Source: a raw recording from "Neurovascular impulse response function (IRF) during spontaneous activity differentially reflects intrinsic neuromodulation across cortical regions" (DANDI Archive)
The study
The authors use widefield imaging of dorsal cortex in awake, head-fixed mice to ask how spontaneous neuronal activity, neuromodulator release and haemodynamics relate; pupil, whisking and body movement track arousal.

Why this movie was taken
It is one of many resting-state recordings, not chosen for what it shows, so it may be uneventful. Female Thy1-jRGECO1a mouse with GRAB-NE and EEG electrodes; windows over both hemispheres, anterior up (picture may be rotated or mirrored). Left: population neuronal calcium (jRGECO1a). Middle: norepinephrine (GRAB-NE). Right: total haemoglobin (blood volume). Same field in each; black is outside exposed cortex. Grey is change from each pixel's clip median, brighter is more: calcium -6.2 to +8.3% dF/F, GRAB -3.6 to +3.2% dF/F, haemoglobin -2.0 to +2.1 uM. Excerpt 0-54 s, 181 frames, 0.3 s apart; middle and right have every second frame interpolated. Fluorescence is haemoglobin-corrected, but vessel artefacts can remain; motion and bleaching uncorrected; smoothed; single cells not resolved; no spatial scale. No stimulus. Pupil (% of eye diameter, recording median 36): 46-49 in the first 10 s, 27 near 34-36 s, about 40 from 40 s.

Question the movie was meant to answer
How do calcium, norepinephrine and blood volume vary over space and time at rest, and does their relation depend on arousal?

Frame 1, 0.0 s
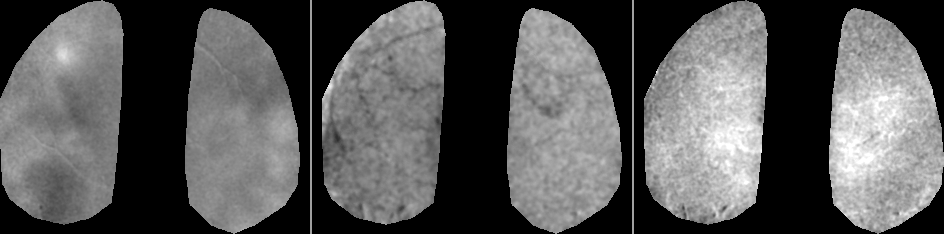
Three coupled systems share this dorsal cortex. Thy1-driven jRGECO1a reports population calcium, mainly from excitatory pyramidal neurons and their processes. GRAB-NE reports extracellular norepinephrine, supplied by widely branching locus coeruleus axons. Total haemoglobin reports blood volume, set largely by the tone of arterioles. In other work, active neurons dilate nearby arterioles over about a second or more, whereas norepinephrine rises with arousal, shifts cortical state and can constrict vessels. With no stimulus, the recording asks whether blood volume follows local neurons, brain-wide norepinephrine or both, and whether that balance changes with arousal.

The mouse starts fairly aroused: its pupil is 46-49%, against a recording median of 36. Neuronal activity is patchy rather than globally synchronous, with a small focus of raised calcium in anterior cortex of one hemisphere, probably frontal motor cortex, and a low patch at its posterior end, probably visual cortex; neither has an obvious match across the midline. Norepinephrine is near its clip median, slightly lower in that same hemisphere, so the wide pupil is not accompanied by a clear peak here. Blood volume is already raised in mid-to-posterior medial cortex of both hemispheres, without a matching calcium pattern. This may be the delayed result of activity before the clip, or slow bilateral vasomotion; one frame cannot separate them.

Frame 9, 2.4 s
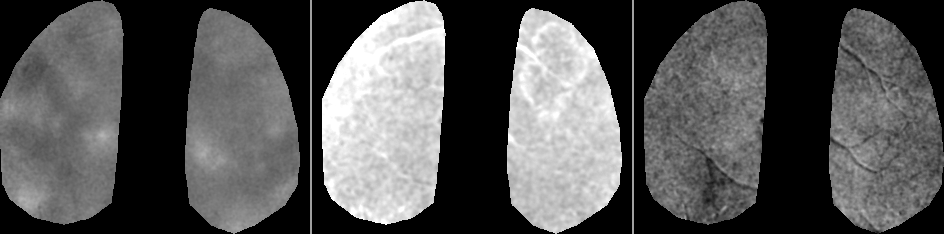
Norepinephrine rises across both hemispheres, but not steadily: GRAB-NE climbs about 1% by 1.2 s, drops back by 1.8 s, then jumps about 2% in one measured step to 2.4 s, most strongly in anterolateral cortex of one hemisphere. So broad a rise in a wide-pupilled mouse fits a locus coeruleus burst, but vessel outlines flip from dark to bright, so movement or residual haemoglobin signal probably adds to the jump.

The medial blood-volume rise collapses by 0.6 s, before the steep GRAB-NE increase, so that late surge cannot have started the fall; arterioles may be relaxing back, helped by pressure or movement. Blood volume then partly recovers and slips again as GRAB-NE jumps. The two slow signals oppose each other in the first and last steps but move together in between, which is weak evidence for noradrenergic constriction.

Neuronal calcium changes faster and more locally. At 0.6 s lateral neurons of one hemisphere fire intensely and alone, and by 1.5 s the same territory is very quiet. Weaker, roughly matching patches light up in both hemispheres at 0.9 s in anterior-medial cortex and at 2.4 s farther back, perhaps paired by callosal links or shared thalamic input. Blood volume shows no clear answer to these patches within this short window.

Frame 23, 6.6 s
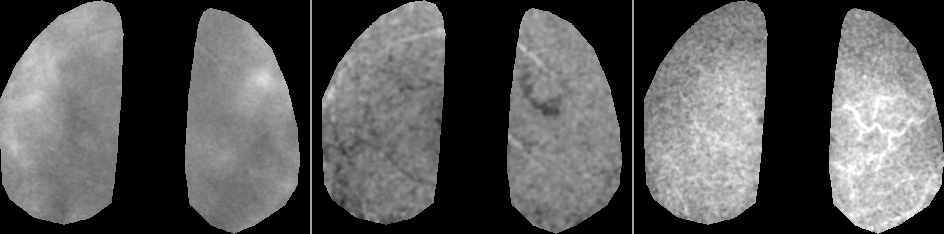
Norepinephrine does not stay high: GRAB-NE falls back by 3.0 s, drifts up by about 1% to 5.4 s, peaks again at 6.0 s and drops by 6.6 s. Clearance and sensor unbinding usually take about a second or longer, and blood volume flips oppositely within the same 0.6 s steps. My earlier locus coeruleus burst therefore looks doubtful; brain movement or imperfect haemoglobin correction probably produced much of both jumps.

Neurons keep reorganising in rough bilateral register. Anterolateral cortex is quiet on both sides at 5.1 s, patches light up in central cortex at 6.0 s, and calcium is raised anterolaterally by 6.6 s, probably in sensorimotor cortex.

Blood volume stays up to 3.6 s, drops by 4.2 s and remains slightly low until 6.0 s, then rises broadly by 6.6 s, outlining a branching surface vessel tree in one hemisphere. Arteriolar dilation following the central activity is plausible, but so abrupt a step is fast for vessel muscle, so the next second must show whether it lasts.

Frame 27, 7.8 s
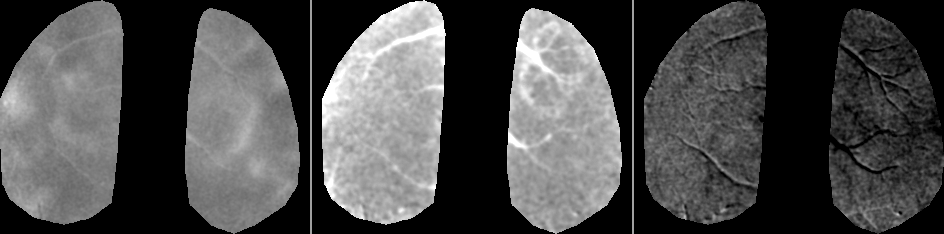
Blood volume collapses across both hemispheres by 7.8 s, and the loss is deepest in surface vessels. The tortuous tree raised at 6.6 s, probably arterial, is already fading at 6.9 s, so my suggested dilation after central activity did not last. Smoother vessels that widen toward the midline then darken, most clearly in one hemisphere; these are probably veins draining to the sagittal sinus. So fast a venous loss suggests a pressure change or body movement more than arteriolar constriction alone, and paired light and dark vessel edges point to some tissue shift.

GRAB-NE rises over two successive measured steps, which makes norepinephrine release more plausible than in the earlier single jumps. However, it is brightest along these same vessels, so incomplete haemoglobin correction must inflate it.

Neurons fire in matching anterolateral foci at 6.9 s. Activity then moves to central cortex, and by 7.8 s forms faint bilateral arcs, possibly a spreading wave.

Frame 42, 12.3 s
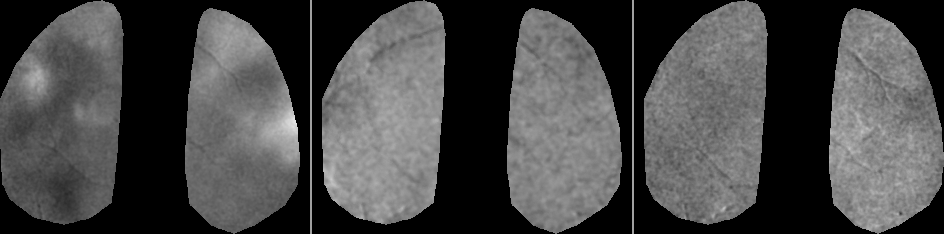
Norepinephrine builds gradually while neurons switch from diffuse to strongly focal activity. GRAB-NE is still raised at 8.4 s although blood volume rebounds and vessels reverse in both signals, so the vessel-lined part of the earlier rise was optical. It reaches its median by 9.0 s, then climbs at every measured step to about 1% above it at 11.4 s and holds to 12.0 s. This slow, diffuse rise, with the pupil still above 40% and blood volume only slightly low, is a better candidate for tonic release than the earlier jumps, although it is falling again at 12.3 s.

Calcium is broadly raised at 8.4-8.7 s and again at 9.3 s; by 10.2 s intense anterolateral foci light up on both sides and much medial cortex goes quiet. The anterior pair persists at 10.8 s, then activity spreads posteriorly and shifts to more lateral patches, still unequal across the midline at 12.3 s. These are probably sensorimotor areas sharing callosal or thalamic input.

Blood volume bears no resemblance to the preceding calcium pattern until about 10 s, when shared, vessel-lined changes dominate. From 11.4 s it does: the tortuous, probably arterial, tree darkens over medial cortex that had fallen quiet about a second earlier while anterolateral cortex stays relatively high, as local neurovascular coupling predicts.

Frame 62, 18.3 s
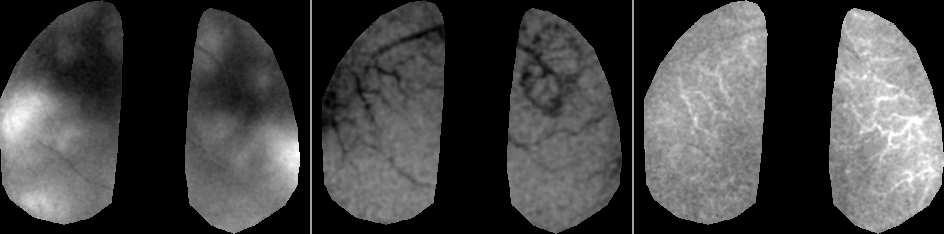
Surface arteries gain blood across both hemispheres soon after strong bilateral neuronal activity, so functional hyperaemia is plausible here. At 12.9 s frontal and lateral neurons fire intensely in one hemisphere and more weakly opposite; calcium then shifts among smaller patches. By 17.4 s neurons fire strongly in matching lateral areas, probably sensorimotor cortex, pause at 17.7 s and reignite at 18.0-18.3 s, when anterior and medial cortex falls very quiet. Blood volume, low from 15.6 to 17.4 s, now climbs, and tortuous, branching, probably arterial trees stand out. In one hemisphere they lie near the active lateral focus; in the other they cross quiet cortex, so brain-wide dilation or a pressure change must contribute.

GRAB-NE dips at 12.6 s as blood rises and rebounds along vessels at 13.8 s, so both are suspect. At 16.2 s it is broadly raised with less vessel patterning, a better candidate for norepinephrine release, though blood volume was already falling at 15.3 s, so this rise probably did not start the constriction. GRAB-NE then falls at every measured step while the pupil narrows from about 42 to 34%, and the fall begins before blood returns. That order fits waning locus coeruleus drive, whose withdrawal may have helped the arteries dilate; its darker vessels at 18.3 s probably add residual haemoglobin absorption.

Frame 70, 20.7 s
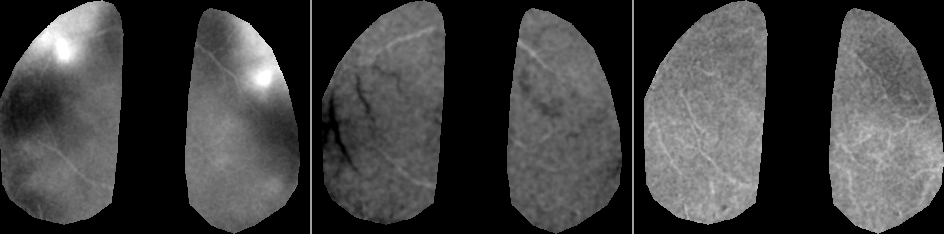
Local neurovascular coupling now has its clearest support. Lateral, probably sensorimotor, neurons intensify at 18.6 s, first in one hemisphere, and by 19.2 s both sides are strongly active amid a wide posterior-medial rise. By 19.5 s that activity has collapsed. Blood volume, broad at 18.6 s, concentrates in lateral cortex of both hemispheres at 19.2-19.8 s, outlasting the firing and trailing its onset by one to two seconds, as arteriolar dilation would. My emphasis on brain-wide dilation was too strong: local coupling probably shapes much of this response. By 20.7 s arterial trees fade while smooth, probably venous, vessels toward the midline stand out, possibly passing the blood downstream.

Intense paired foci ignite in anterolateral cortex at 20.7 s. Lateral areas had already been quiet since 19.5 s, so the foci did not silence them. Blood has not followed yet.

GRAB-NE is low in both hemispheres throughout, about 1-2% below its median and lowest so far, with the pupil down to 34%, which fits reduced norepinephrine. Between 19.8 and 20.4 s it falls further although blood volume falls slightly too, so extra absorption is an unlikely cause of that step. Its dark, branching lateral patch, deepest in one hemisphere, remains suspect.

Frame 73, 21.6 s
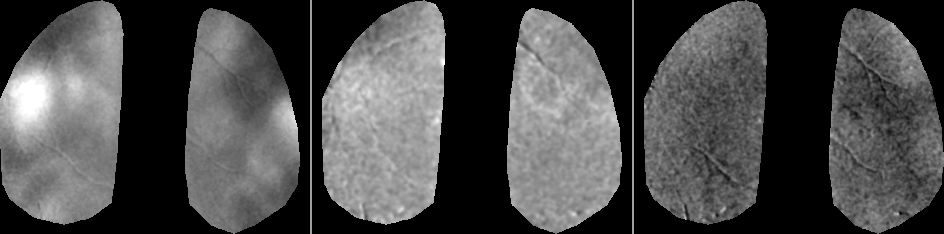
Neurons swing rapidly between two paired networks, probably both sensorimotor. The anterolateral foci fade by 21.0 s as lateral cortex lights up, rekindle in the same places at 21.3 s, then give way by 21.6 s to an intense lateral focus. Lateral activity is stronger in one hemisphere at 21.0-21.3 s and in the other at 21.6 s, so callosal or thalamic coupling does not keep the sides equal. Anterior and lateral foci coexist at 21.3 s in one hemisphere, which again argues against one simply silencing the other. Sampling every 0.3 s could also disguise faster, perhaps delta-range, alternation.

Blood volume drops broadly by 21.6 s, but is relatively spared in anterolateral cortex, clearest in one hemisphere where it was low at 20.7 s. This fits local dilation about a second after firing, against a wider fall.

GRAB-NE climbs from its low point in two successive measured steps, by more than 2% in all, as blood volume falls. Two steps suit release better than a single jump, so norepinephrine may be recovering and adding to the constriction. Yet the signals mirror each other step for step, and paired light-dark vessel edges make movement or imperfect correction a likely contributor.

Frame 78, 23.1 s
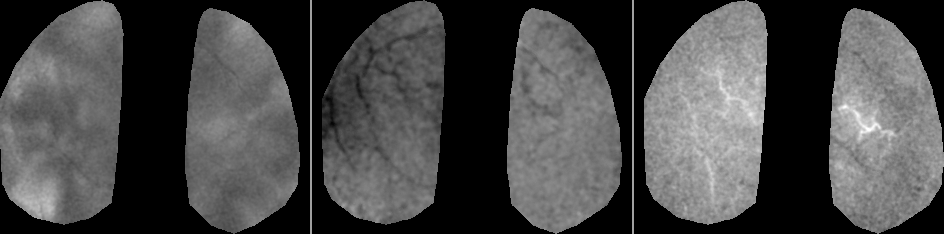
Surface arteries now gain blood in both hemispheres shortly after strong central activity, which fits functional hyperaemia. Neurons relight the paired anterolateral foci at 21.9 s while one lateral patch lingers, then by 22.2 s fire broadly in central-medial cortex on both sides as anterolateral areas go quiet. The alternation I described thus ends in a third, more medial network, and by 23.1 s calcium is subdued apart from a posterolateral patch.

Blood volume stays low until 22.2 s, then climbs, and tortuous, probably arterial, branches brighten in central-medial cortex by 22.8 s and further by 23.1 s. Their location suits dilation spreading upstream from the active tissue, though a lag under a second is short and the wider rise needs earlier firing, pressure or shared tone too.

GRAB-NE stays high to 22.2 s, then drops as blood returns, mainly in one hemisphere. Norepinephrine withdrawal could aid dilation, but this one-sided fall, etched along anterolateral vessels, more likely includes optical artefact.

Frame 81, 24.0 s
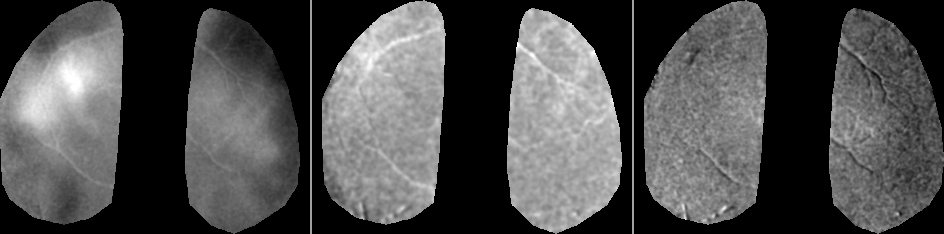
Neurons in one hemisphere come to dominate after a brief bilateral phase. Anterolateral activity rises on one side at 23.4 s and becomes paired foci by 23.7 s. By 24.0 s a larger, brighter field, with a new focus nearer the midline, lights up in the opposite hemisphere, while anterior cortex on the first side falls quiet. Callosal or thalamic input may pair these sensorimotor areas, but local recurrent excitation probably sustains the uneven response.

The arterial trees peak at 23.4 s and largely fade by 24.0 s as blood volume falls widely. So brief a rise weakens my functional hyperaemia reading; pressure or movement probably contributed.

GRAB-NE rises steeply in both hemispheres over the same 0.6 s. A phasic norepinephrine release is possible, but its constriction should lag. Vessels also brighten in GRAB-NE and calcium while showing light-dark edges in blood volume, so tissue shift or incomplete haemoglobin correction probably inflates this rise.

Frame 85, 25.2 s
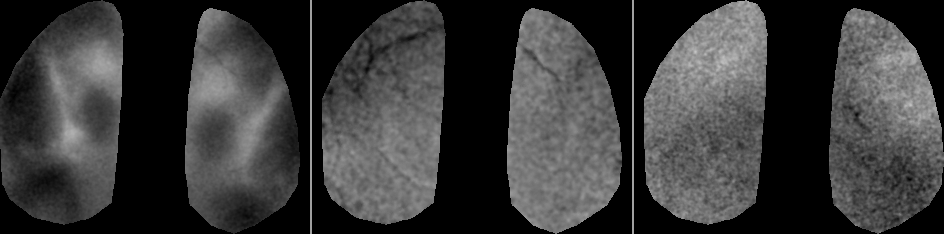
Neurons recover bilateral symmetry within about a second. One hemisphere still dominates at 24.3 s, with activity now across its lateral cortex, but by 24.6 s anterior-central neurons are raised on both sides. By 25.2 s each hemisphere has a narrow oblique calcium band, running posteromedially between very quiet lateral cortex and a quiet medial patch, plus an anterior-medial patch. So close a mirror match favours callosal or shared thalamic drive; the bands may follow boundaries between sensorimotor areas.

Blood volume falls a little to 24.6 s, then rises diffusely across anterior cortex of both hemispheres while posterior cortex stays low. Coming about 1.2-1.5 s after the anterolateral firing, and without strong vessel edges, this fits local arteriolar dilation better than the last arterial flash. Its wide, two-sided extent after uneven firing suggests shared drive too.

GRAB-NE falls in both measured steps, undoing the 24.0 s rise and weakening that release reading. Blood volume drops during the first step, so extra absorption cannot explain it; the later dark anterior vessels may reflect residual haemoglobin.

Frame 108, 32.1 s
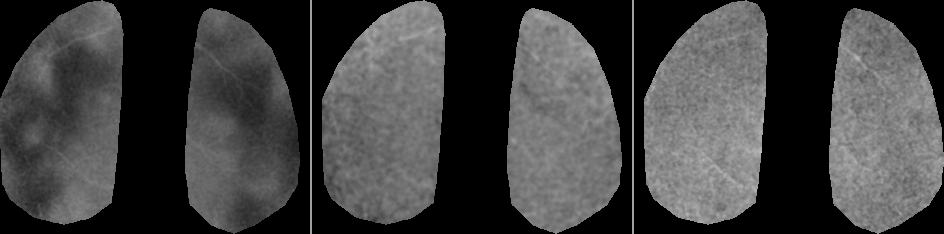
Blood volume repeatedly follows local firing here. The anterior rise strengthens to 25.8 s with posterior cortex still low, keeping its resemblance to calcium about a second earlier, then extends over nearly all cortex by 26.4 s, so a shared component joins the local one.

Neurons meanwhile cycle through familiar paired networks. Calcium is low almost everywhere at 26.4 s; anterolateral and lateral foci ignite on both sides at 26.7-27.0 s, and the anterior pair returns at 27.6 s. At 28.2-28.5 s lateral, probably sensorimotor, neurons fire intensely in both hemispheres while central cortex does not. Blood volume then concentrates laterally at 28.8-29.4 s, to about 1 uM in one hemisphere but only 0.4 in the other, although the firing was at least as strong there. Dilation is therefore local but unequal across the midline. At 29.7 s the oblique bands recur, supporting my idea that they follow fixed sensorimotor boundaries; activity is subdued by 32.1 s.

GRAB-NE shows no brain-wide surge. Its lateral dip in the less-perfused hemisphere, about 2% by 29.4 s, appears where blood volume is modestly up after the same firing, so residual haemoglobin is a likely contributor. A broader fall to about -1% at 31.2-31.8 s accompanies raised blood volume on both sides and lasts too briefly to read as norepinephrine withdrawal.

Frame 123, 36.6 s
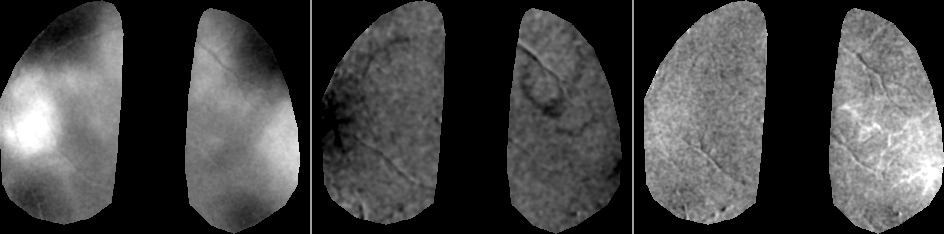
Norepinephrine now declines across both hemispheres as the pupil reaches its smallest, about 27% near 34-36 s. GRAB-NE jumps to about +1% at 33.0 s with blood volume down, so that peak is suspect, but it then sinks at every measured step to -1.7% at 36.0 s. From 34.8 to 36.0 s mean blood volume hardly changes, so added absorption cannot explain the broad fall, which fits waning locus coeruleus drive. The dark, branching lateral patch is vessel-shaped and probably optical.

Neurons fall silent almost everywhere at 33.3 s, in both hemispheres at once, having been near their median 0.3 s before and recovering as fast. So brief and global a loss resembles a down state, as in the slow waves of a drowsy brain. Large bouts follow: paired anterolateral and posterolateral foci at 34.2-34.5 s, then lateral, probably sensorimotor, cortex from 35.1 s, flickering off at 35.4 s, with the stronger side swapping repeatedly while anterolateral cortex goes quiet.

Blood gathers along the anterolateral margins of both hemispheres at 33.6-34.2 s, about a second after firing there. It then builds in posterolateral cortex of one hemisphere by 35.4 s and fills its tortuous, probably arterial, tree through 36.6 s. This supports functional hyperaemia, perhaps aided by falling noradrenergic tone. The equally active opposite side gains less than half as much.

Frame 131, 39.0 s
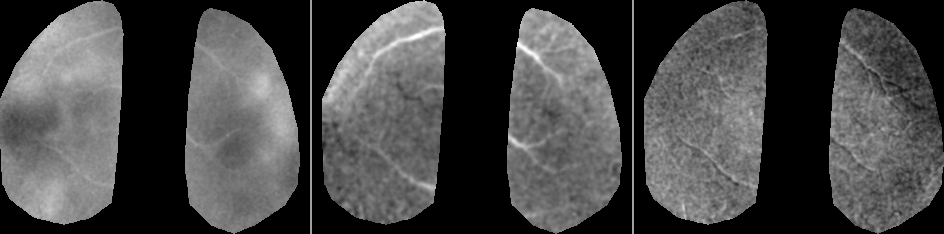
Blood volume surges in this low-arousal phase, about as high as at 18.6 s but for longer, then drains within one step. Neurons shift at 36.9 s from the lateral foci to central-medial cortex, more strongly in the hemisphere already gaining blood, stay broadly active to about 38.1 s and quieten by 38.4-38.7 s. There the arterial tree brightens centrally, and by 37.8 s blood fills the tissue between its branches, holding to 38.4 s. This fits dilation reaching smaller vessels about a second after firing, although the central branches were already bright at 36.6 s, so earlier activity or shared tone contributed. The opposite medial arteries follow by 37.8-38.4 s, so the response is less one-sided than the lateral build-up.

Norepinephrine gives no clear signal. GRAB-NE rebounds by 37.2 s as blood volume dips and vessels brighten, sinks again to about -1.8%, among its lowest values, at 38.4 s as blood peaks, and rebounds by 39.0 s as blood empties. This mirroring at every step could reflect changing noradrenergic constriction, but sensor unbinding and vessel muscle are slow for it, so residual absorption or movement probably supplies much of the swing. Pupil diameter and body movement begin to rise in the same seconds, so renewed locus coeruleus drive is plausible without being shown; fading neuronal drive could also end the dilation.

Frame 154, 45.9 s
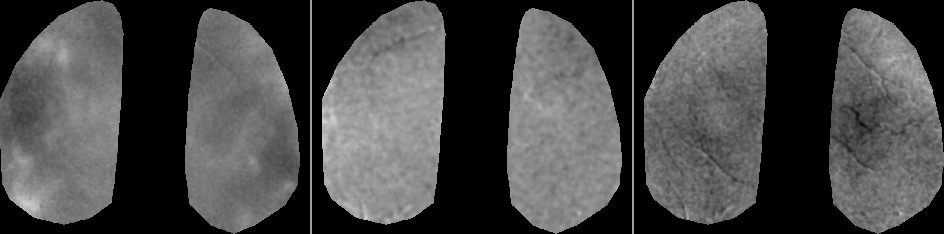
Norepinephrine swings rather than settles as the mouse re-arouses, with the pupil near 40%. GRAB-NE spikes to +1.8% at 39.6 s along bright vessels, collapses by 40.2 s as blood volume rises, reaches +1.1% at 41.4 s and is below its median again at 42.0 s, with blood volume usually moving the other way. Only from 42.6 to 43.8 s does it stay modestly raised, without bright vessels, before returning to its median. Averaged over these seconds it has recovered from its low-arousal trough, which fits partly renewed locus coeruleus drive; the individual spikes are too fast to trust.

Lateral, probably sensorimotor, neurons fire intensely on both sides at 40.8 s and again at 43.2 s. Blood volume rises in lateral cortex of both hemispheres by 42.0 s, about 1.2 s after the first burst and more strongly in the usual hemisphere, so local coupling survives re-arousal, but the gain is gone by 42.6 s. Tortuous, probably arterial, branches darken over central cortex at 43.2 and 45.6 s, when neurons there have been subdued.

At 44.4-45.0 s a lateral focus dominates one hemisphere. The familiar paired anterolateral foci reignite at 45.3 s and widen at 45.6 s into strong anterior activity on both sides, which collapses by 45.9 s to a weak posterolateral patch. Blood has had no time to answer that burst.

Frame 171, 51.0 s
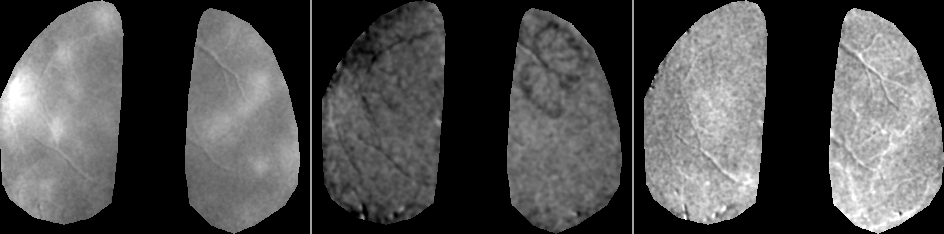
Blood volume answers local firing in some bursts and not in others as the mouse stays re-aroused. It climbs steeply in anterolateral cortex of both hemispheres by 46.2-46.8 s, about a second after the broad anterior burst at 45.6 s, as arteriolar dilation would. Lateral, probably sensorimotor, neurons fire intensely on both sides at 46.8 s, but for a single 0.3 s sample, and blood volume then falls until 48.0-48.6 s, deepest in central and lateral cortex. Calcium is low over much of cortex in the second after that burst, so lost vasodilator drive is the simplest reason for the fall. GRAB-NE is only about 0.2% above its median at 47.4-48.0 s, so strong noradrenergic constriction is not shown.

Posterior neurons of both hemispheres fire strongly at 49.5 s and central ones at 49.8 s. By 50.7 s blood gathers in posterior cortex, and by 51.0 s it floods both hemispheres and fills arterial trees. The posterior onset suits local dilation; the rapid spread over the whole cortex needs shared dilation or a pressure change too. The lateral focus that lights up at 51.0 s in one hemisphere is too late to be its cause.

GRAB-NE falls anteriorly at 46.2-46.8 s where blood has risen, and collapses broadly at 51.0 s with darkened vessels. With the pupil still near 40%, artefact probably exaggerates any norepinephrine withdrawal.

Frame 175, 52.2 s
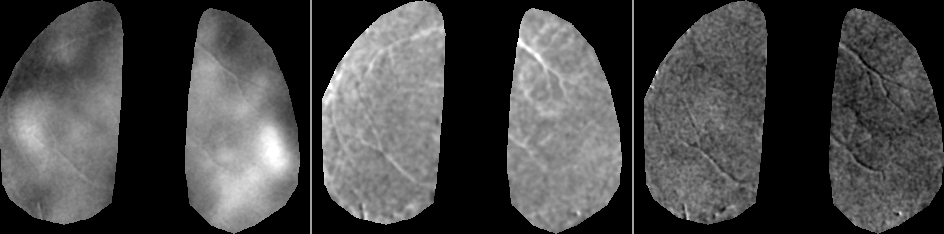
Blood drains from both hemispheres within about a second, so the flood at 51.0 s was no lasting dilation. Tortuous, probably arterial, branches lose their extra blood by 51.6 s and fall below median by 52.2 s, most deeply in the hemisphere that had gained most. Such a fast, shared reversal points to pressure or movement more than arteriolar muscle alone, and the light-dark edges along the smooth vessels suggest tissue shift.

GRAB-NE rebounds broadly as blood volume falls, mostly by 51.6 s, then brightens along vessels, ending only slightly above its median. The collapse at 51.0 s was therefore probably mainly artefact, with no sign here of a lasting change in norepinephrine.

Neurons relight the familiar paired anterolateral foci at 51.3 s, joined in one hemisphere by lateral firing. The pair lasts until 51.9 s, then anterior cortex falls quiet as an intense posterolateral focus and a posterior rise ignite, mainly in the opposite hemisphere. No local blood gain follows the anterolateral foci by 52.2 s, but under a second is too soon to judge coupling.

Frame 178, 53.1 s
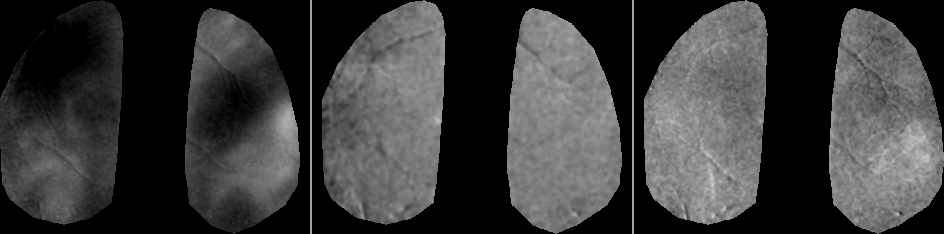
Local neurovascular coupling shows clearly again in the re-aroused mouse. Posterolateral neurons that fired intensely at 52.2 s stay active, the focus moving farther back by 52.8 s, and blood then gathers in that same lateral-posterior cortex, faintly at 52.8 s and clearly by 53.1 s. A compact patch about a second after firing fits arteriolar dilation filling small vessels. The opposite lateral neurons, less active at 52.2-52.5 s, are followed by only a modest, diffuse rise; blood recovers widely in both hemispheres, so a shared component remains.

Paired anterolateral foci rekindle at 52.5 s around a quiet centre. By 53.1 s neurons fall nearly silent across most of the less-perfused hemisphere, deepest anteriorly, and in central cortex opposite; this abrupt loss is probably a down state, from withdrawn excitation or inhibition. A similar near-silence came at 33.3 s with a much smaller pupil, so such states are not confined to the lowest arousal.

GRAB-NE falls by 52.8 s as blood returns and vessels flip dark, so this is not clear norepinephrine withdrawal.

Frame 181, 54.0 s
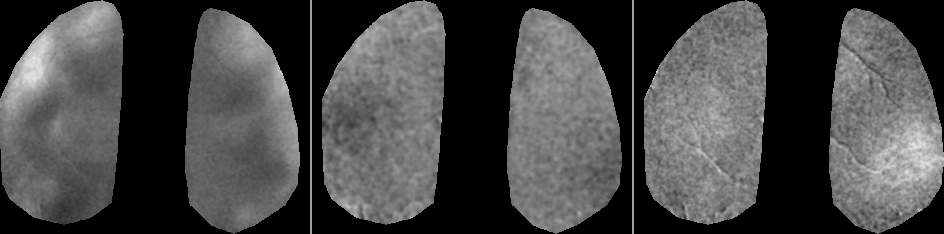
Local neurovascular coupling holds: blood volume in the posterolateral cortex of one hemisphere strengthens by 53.4 s and stays high to 54.0 s, although the neurons there have largely quietened by 53.7 s. A diffuse patch that outlasts its firing fits dilation of local arterioles better than the shared flashes of pressure or movement. One episode cannot show how arousal changes this coupling.

The silent areas reactivate abruptly. By 53.4 s central and medial neurons fire broadly on both sides, including the previously quiet central cortex; activity then subsides, and by 54.0 s an anterolateral focus dominates one hemisphere, with a weaker counterpart opposite. This quick rebound supports my down-state reading, and recurrent excitation or thalamic input probably drove it. Blood has had no time to respond.

GRAB-NE shows no broad surge. A lateral dip of about 1% remains in the less-perfused hemisphere as vessel outlines fade. Lateral neurons there had fired until 52.5 s and blood volume was slightly up at 52.8-53.4 s, so the dip follows local activity as earlier ones did; residual haemoglobin is likely, and local norepinephrine decline remains possible.

